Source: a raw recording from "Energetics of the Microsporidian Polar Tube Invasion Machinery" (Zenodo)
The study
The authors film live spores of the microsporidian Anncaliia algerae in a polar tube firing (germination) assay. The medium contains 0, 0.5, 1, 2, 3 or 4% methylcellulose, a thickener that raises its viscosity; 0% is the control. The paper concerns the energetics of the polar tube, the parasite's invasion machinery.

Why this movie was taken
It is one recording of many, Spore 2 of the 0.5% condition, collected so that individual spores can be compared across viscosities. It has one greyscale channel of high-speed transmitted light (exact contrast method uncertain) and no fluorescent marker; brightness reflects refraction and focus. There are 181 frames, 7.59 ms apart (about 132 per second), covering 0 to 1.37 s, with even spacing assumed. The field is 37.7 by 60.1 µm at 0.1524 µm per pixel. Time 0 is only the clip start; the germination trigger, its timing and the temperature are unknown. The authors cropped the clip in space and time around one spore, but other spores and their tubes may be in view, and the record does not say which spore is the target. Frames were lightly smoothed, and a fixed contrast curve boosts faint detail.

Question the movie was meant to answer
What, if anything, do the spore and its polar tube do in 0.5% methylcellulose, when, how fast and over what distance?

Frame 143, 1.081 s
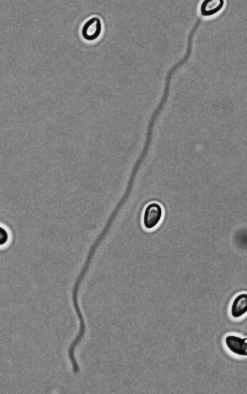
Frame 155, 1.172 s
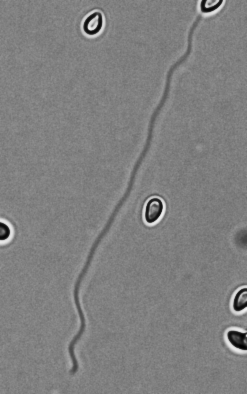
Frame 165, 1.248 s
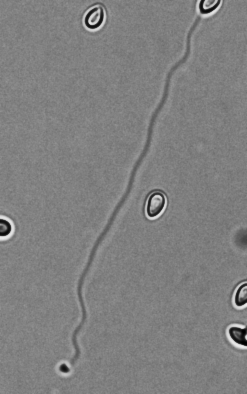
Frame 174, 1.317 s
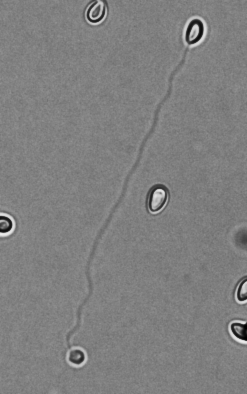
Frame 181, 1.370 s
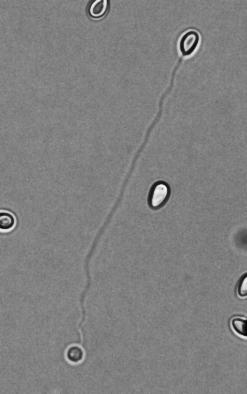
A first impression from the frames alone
The volume gained by the emerging body suggests the tube was holding much of the sporoplasm in a dilated lumen. Seen: the body grows from about 1.5 to 2.3 µm while the tube loses roughly half its contrast. Inference: if the body is spherical, it goes from about 1.8 to 6.4 µm³, a gain of about 4.6 µm³. A 60 µm tube with a 0.1 µm bore holds only about 0.5 µm³. Supplying the gain from the tube alone would need an average bore near 0.3 µm. So the tube may be dilated and act as a pressurised store during the plateau, which fits the spore paling by about 0.85 s, well before anything emerges. The alternative is rapid water uptake by the sporoplasm after it exits. The two make different predictions about tube width and the timing of growth. The summary's volume comparison did not consider tube storage.

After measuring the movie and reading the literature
Polar tube fades as its droplet grows
In one measured movie, a parasite droplet grows at the tip of its firing tube over the same tenth of a second in which the tube loses half its contrast, which fits contents already waiting inside a tube wider than the usual 0.1 micrometre figure, although the tube's bore itself could not be seen.

Limits first: the bore is below optical resolution, osmolarity was not varied and nothing is labelled, so storage and swelling cannot be fully separated here. The volume argument rests on one event.

A fired Anncaliia algerae spore holds its extended tube for over half a second, then releases a body from the tip. The reader proposed that this volume had been stored in a dilated tube. The description holds. The body grows from 1.41 to 2.28 µm between frames 164 and 178, about 1.5 to 6.2 µm³ if spherical, while the tube loses 53% of its contrast. The body is flat within about 15 ms of the tube reaching its floor, the outcome the reader said would favour storage. The fade reaches half first near the spore, as expected if a column moves out. The tube also shortens, about 62.6 to 54.6 µm in projection.

Neighbouring spores defocus late in the clip, but tube contrast rose slowly through that drift and then collapsed in ten frames. Counting the main movie, an abrupt fade accompanies exit in five of five events and is absent in the one movie without exit, where only a slow decline occurs. Two of these have stationary neighbours. In the movie without exit, the spore interior pales with no body released, which suggests that material leaves the spore before delivery.

Several measurements do not fit simply. In the main movie the body lags: the tube is 99% faded when the body has 83% of its volume. In 0.5% Spore 8 the tube fades for a few frames after the blurred body outline is flat, and in 0.5% Spore 1 most fading comes late in growth. In 0% Spore 14 the distal tube largely recovers its contrast and the defocused edges do not move in, so neither complete emptying nor narrowing is shown there. 

Holding the final body would need a mean bore of 0.35-0.38 µm, against about 0.5 µm³ held at 0.1 µm. A flattened body, a denser column that hydrates on exit, or a late push from the spore would lower that figure; the source paper proposes buckling that displaces 1-2 µm³. A pressurised elastic store is untested, though recoil fits.

The source models a 100 nm tube and, in the parts read, gives no body-volume budget. The nearest opened paper shows cargo-filled tubes wider than empty ones in Vairimorpha necatrix, with volume quadrupling and shortening after emergence. What is left as new is one live, timed match in A. algerae and its volume budget: a new case of a known kind.

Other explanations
1) Water uptake after exit supplies most growth. For: body lags the tube by 1-3 frames; a dense narrow column that hydrates would give the same contrast. Against: growth stops within about 15 ms of emptying (one event); flux about 10 times a generous membrane estimate (inference). About 0.2 as main source; a share of up to about 20% easily.
2) Most volume comes straight from the spore at exit, the tube being a conduit. For: the source proposes late buckling displacing 1.0-2.05 µm³, and its germinated spores are 3.3 µm³ smaller; its pressures (51-390 atm) mean that flow through a narrow bore cannot be excluded on pressure alone. Against: spore outline within about 3% through exit in 0% Spore 14, one movie, 2D only; main spore is cut by the frame edge until about f169. About 0.2 as main source.
3) Focus or drift makes the fade. For: neighbours defocus in the main movie, and slow contrast declines occur without exit (1% Spore 3; control tube in the 4% movie 52 to 42). Against: abrupt fade in the main movie against the drift; stationary neighbours in 0.5% Spore 8 and 4% Spore 7. About 0.04.
4) Projection: a flattened body would inflate the volume. Half the volume still needs about 0.26 µm. About 0.1 as a material error.

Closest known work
NEAREST: PMC10931468 (opened by keyword), Vairimorpha necatrix cryo-tomography. Same: cargo-filled tubes wider (>120 nm) than empty ones, internal diameter nearly doubled and volume quadrupled; stasis during sporoplasm passage, shortening after emergence. Differs: other species, static snapshots, 60-190 nm. Left as new: one live, frame-by-frame match of tube fading and body growth in A. algerae, plus a volume budget.
PMC7526891 (opened by keyword): A. algerae live imaging; cargo emergence and shortening (3% at 3 s in A. algerae; about 13% projected here); tube taken as about 100 nm.
PMC10942582 (opened): source; 100 nm tube, buckling-driven expulsion.
PMC7040029 (opened by keyword): review; tube protein elasticity probably important for sporoplasm passage.
PMC7021473 (abstract only): Nosema bombycis isolated sporoplasm about 3.64 µm.
PMC2109716 (Weidner 1976): not in the open collection, so earlier reports of distension are unchecked.

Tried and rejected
Body sizing by dark area and radial profile failed on curled shapes; replaced by a check. The 12% tube FWHM drop was rejected as a bore measure. A coherent optical forward model gave a cylinder of 0.25-0.4 µm at body-like index, but its contrast (about -17) is half the loaded value, body fits were poor (rms 9-13 grey levels), and it tests dry mass, not volume; not used. The shrinking silhouette of 1% Spore 3 (14.1 to 9.1 µm²) was the spore drifting out of a fixed box; tracked dark outline is 6.6-6.9 µm². In 0.5% Spore 1 the proximal contrast box falls to its floor before exit, probably because the tube drifts out of the box, so that trace is not used; the fade there rests on the images. In the 4% movie contrast rises again late (24 to 28, floor about 22) in a box with other structure, so completeness of its fade is uncertain. Defocused body outlines are not true sizes. The reader's 0.85 s paling time is late: 0.43-0.55 s. A pressure argument against a 0.1 µm conduit, used in my first draft, was dropped because the source's own pressures are as high.

